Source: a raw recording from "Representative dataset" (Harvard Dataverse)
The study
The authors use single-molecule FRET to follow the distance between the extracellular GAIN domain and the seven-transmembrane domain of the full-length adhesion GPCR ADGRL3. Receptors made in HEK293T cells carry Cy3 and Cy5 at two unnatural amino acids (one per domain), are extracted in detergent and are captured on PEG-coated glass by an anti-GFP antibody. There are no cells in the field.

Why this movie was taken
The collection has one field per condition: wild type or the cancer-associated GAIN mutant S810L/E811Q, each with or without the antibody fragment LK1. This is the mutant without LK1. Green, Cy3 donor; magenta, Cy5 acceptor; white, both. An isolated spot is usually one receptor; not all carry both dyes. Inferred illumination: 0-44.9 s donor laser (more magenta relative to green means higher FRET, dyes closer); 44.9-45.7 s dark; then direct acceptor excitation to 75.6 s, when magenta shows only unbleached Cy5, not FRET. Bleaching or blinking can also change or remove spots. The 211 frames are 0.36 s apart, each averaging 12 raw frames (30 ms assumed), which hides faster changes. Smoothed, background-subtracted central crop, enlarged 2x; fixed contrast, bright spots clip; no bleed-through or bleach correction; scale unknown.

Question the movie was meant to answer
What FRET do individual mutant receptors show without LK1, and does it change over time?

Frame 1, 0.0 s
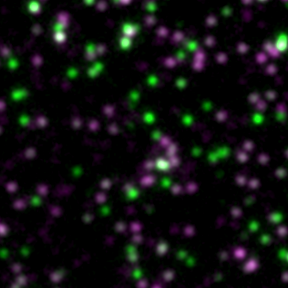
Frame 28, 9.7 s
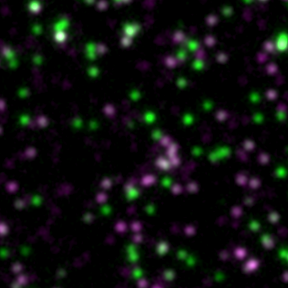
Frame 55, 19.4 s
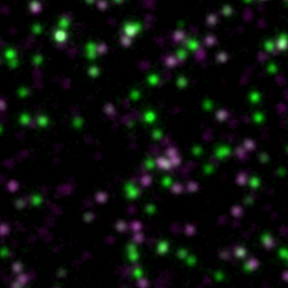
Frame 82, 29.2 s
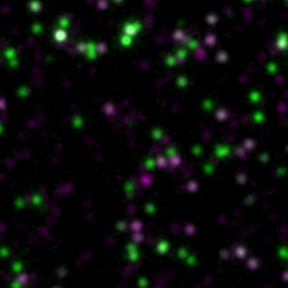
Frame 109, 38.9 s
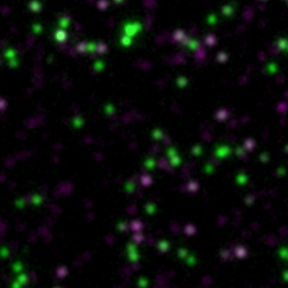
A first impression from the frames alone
One receptor seems to visit three donor-acceptor levels and return to its intermediate one. The notes treat these events separately, but they occur at the same position. The receptor is mixed at 0.0 s, Cy5-rich by 2.2 s, and back to mixed after about 10.4 s. It becomes progressively Cy3-rich from about 29 s, is almost Cy3-only at 41-43.2 s, and is mixed again at 43.6-44.3 s. A clear Cy5 spot lies there at 45.7 s, so a working acceptor is probably still present. Cy3 and Cy5 were noted to change in opposite directions at the first two transitions and at the last. Dwells of many seconds and a return to a similar level are what slow GAIN-7TM exchange would give, and they contrast with the roughly one-second dips elsewhere. Inference: Cy5 blinking could explain the Cy3-only stretch, but it explains the long Cy5-rich stretch less easily.

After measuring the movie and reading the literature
Receptor's "third state" is probably a dark dye
One labelled receptor really moves between three colour levels and comes back near the middle one for the last second, but it sits beside another red molecule, its total light is not constant, and its green-only level looks more like a red dye gone dark than a new receptor shape.

Two decisive tests cannot be run on these files: alternating excitation, to see whether Cy5 is alive during the donor phase, and raw 30 ms traces. Cause is therefore inferred, and all of this concerns one spot.

Seen. The colour changes are real. Cy5 rises over the first 1-1.5 s, halves at about 10.5 s, fades from about 22 s, vanishes at 29.5 s and returns at 43.6 s, with Cy3 moving oppositely at the main steps. Stable spots do nothing then, and drift, clipping and illumination do not explain it. The return lasts only about 1 s before the laser stops.

Also seen: two emitters. Directly excited Cy5 is centred about 2.6 displayed pixels from the donor, and in the Cy3-only stretch the residual red sits on that side, at a brightness expected of a Cy5 excited directly by the donor laser. So the bright Cy5 spot at 45.7 s is mostly a neighbour and does not show that this receptor's acceptor was working. After separating the two, the receptor's acceptor is at zero from 29.5 to 43.2 s, under 18 of 18 fit settings.

Also seen: light is not conserved. The main steps return 0.33-0.44 units of donor per unit of acceptor lost, against a field median of 0.98 (n=17), and total light falls about twofold, the largest change of 26 surviving two-colour spots. A control receptor stays within 6%.

Inferred: the zero level is a reversible dark Cy5, possibly still quenching Cy3 (about 75%). That dark acceptors imitate low FRET under donor-only excitation is established (PMC8863987); a comparable receptor study excluded traces with blinking or unstable totals (PMC10514447).

Against my reading: low slopes are not unique. Three of the other 16 acceptor-loss events, and 6 of 29 steps between non-zero levels in four movies, are equally low. The receptor's own Cy5 cannot be quantified under direct excitation, and its apparent dimming there is unremarkable (21% of 126 spots). Of the three stated refuters, two emitters and an unstable total are met; Cy5 brightness changing in step could not be tested.

What survives is the step between the Cy5-rich and intermediate levels (apparent efficiency 0.74 to 0.48 at gamma 1). Conformation, a second acceptor and dye dimming all remain open. Twelve-frame averaging could also have produced the intermediate level from fast blinking, since the intensities fit a half-and-half mixture, though its low noise would demand switching far faster than 0.36 s. Averaging cannot have produced the multi-second dwells, and the central crop does not matter here.

Short reversible acceptor dips occur in all four movies, with or without LK1; the full sequence was not testable elsewhere. The source paper could not be opened.

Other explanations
1. Slow GAIN-7TM exchange among three distances, as proposed. For: opposed signs, multi-second dwells, and apparent efficiencies of 0.50, 0.48 and 0.47 at start, middle and end (gamma 1). Against: total falls twofold, slopes 0.33-0.44, third level is zero. About 5%.
2. Mixed: level 2 to 3 (0.74 to 0.48) is conformational, zero level is a dark dye. Not excluded; about 20%. Low slope at this step is weak evidence against, since 6 of 29 comparable steps are as low.
3. Second acceptor near the donor switching off at frame 30. Level differences centre within about 1 px of the donor, so it would have to be in the same complex; about 15%.
4. Averaging: level 3 as a 0.36 s mean of fast blinking between level 2 and the dark level. Intensities allow it (weight 0.50, implied dark donor 0.36, inside the observed 0.29-0.53); level 3 is quiet (frame noise 0.017 against 0.047 in level 2), so switching would have to be much faster than 0.36 s. Not excluded; about 10%.
5. Cy3 brightness or environment change alone: explains the dimming and spikes, not the opposed steps.
6. Drift, focus, laser, clipping: excluded.

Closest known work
Nearest opened: PMC8863987 (passages read). Alternating-excitation smFRET shows dark-acceptor dwells being conflated with low-FRET conformations when only donor excitation is used. Same ambiguity; other proteins, freely diffusing, faster.
PMC10514447 (passages read): full-length glucagon receptor, ECD-7TM smFRET, two states; dynamic traces kept only with stable total and no blinking. This spot would fail that filter.
PMC13197066 (passages read): models energy transfer to long-lived Cy5 OFF and radical-anion states; a possible parallel only, since its donor is Cy5 and not Cy3.
PMC9916991 (passages read): emissive Cy5 photo-isomers that may affect FRET; much faster.
PMC11615224 (source): could not be opened.
Left as new: nothing established; one unexplained step in one receptor.

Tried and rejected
Direct-phase dimming as proof that the receptor's own Cy5 fluctuates: withdrawn, 21% of 126 other spots dip as much. Absolute brightness of that Cy5 under direct excitation: withdrawn, depends on the assumed offset. Low slope as a signature unique to photophysics: weakened. Gamma 0.44, which makes total constant to frame 58 (0.379 against 0.374): kept as a possibility for the level 2 to 3 step alone; rejected overall because the frame-60 dip (0.46) and spikes (0.53) still break it. First gamma estimate (1.16) included clipped events and was replaced. Long reversible dark periods: count contaminated by bleaching followed by donor loss. Control receptor (211, 19): two brief reciprocal dips, later acceptor loss at slope 1.07, 9-frame median total constant within 6%, so the method recognises a conserved total.

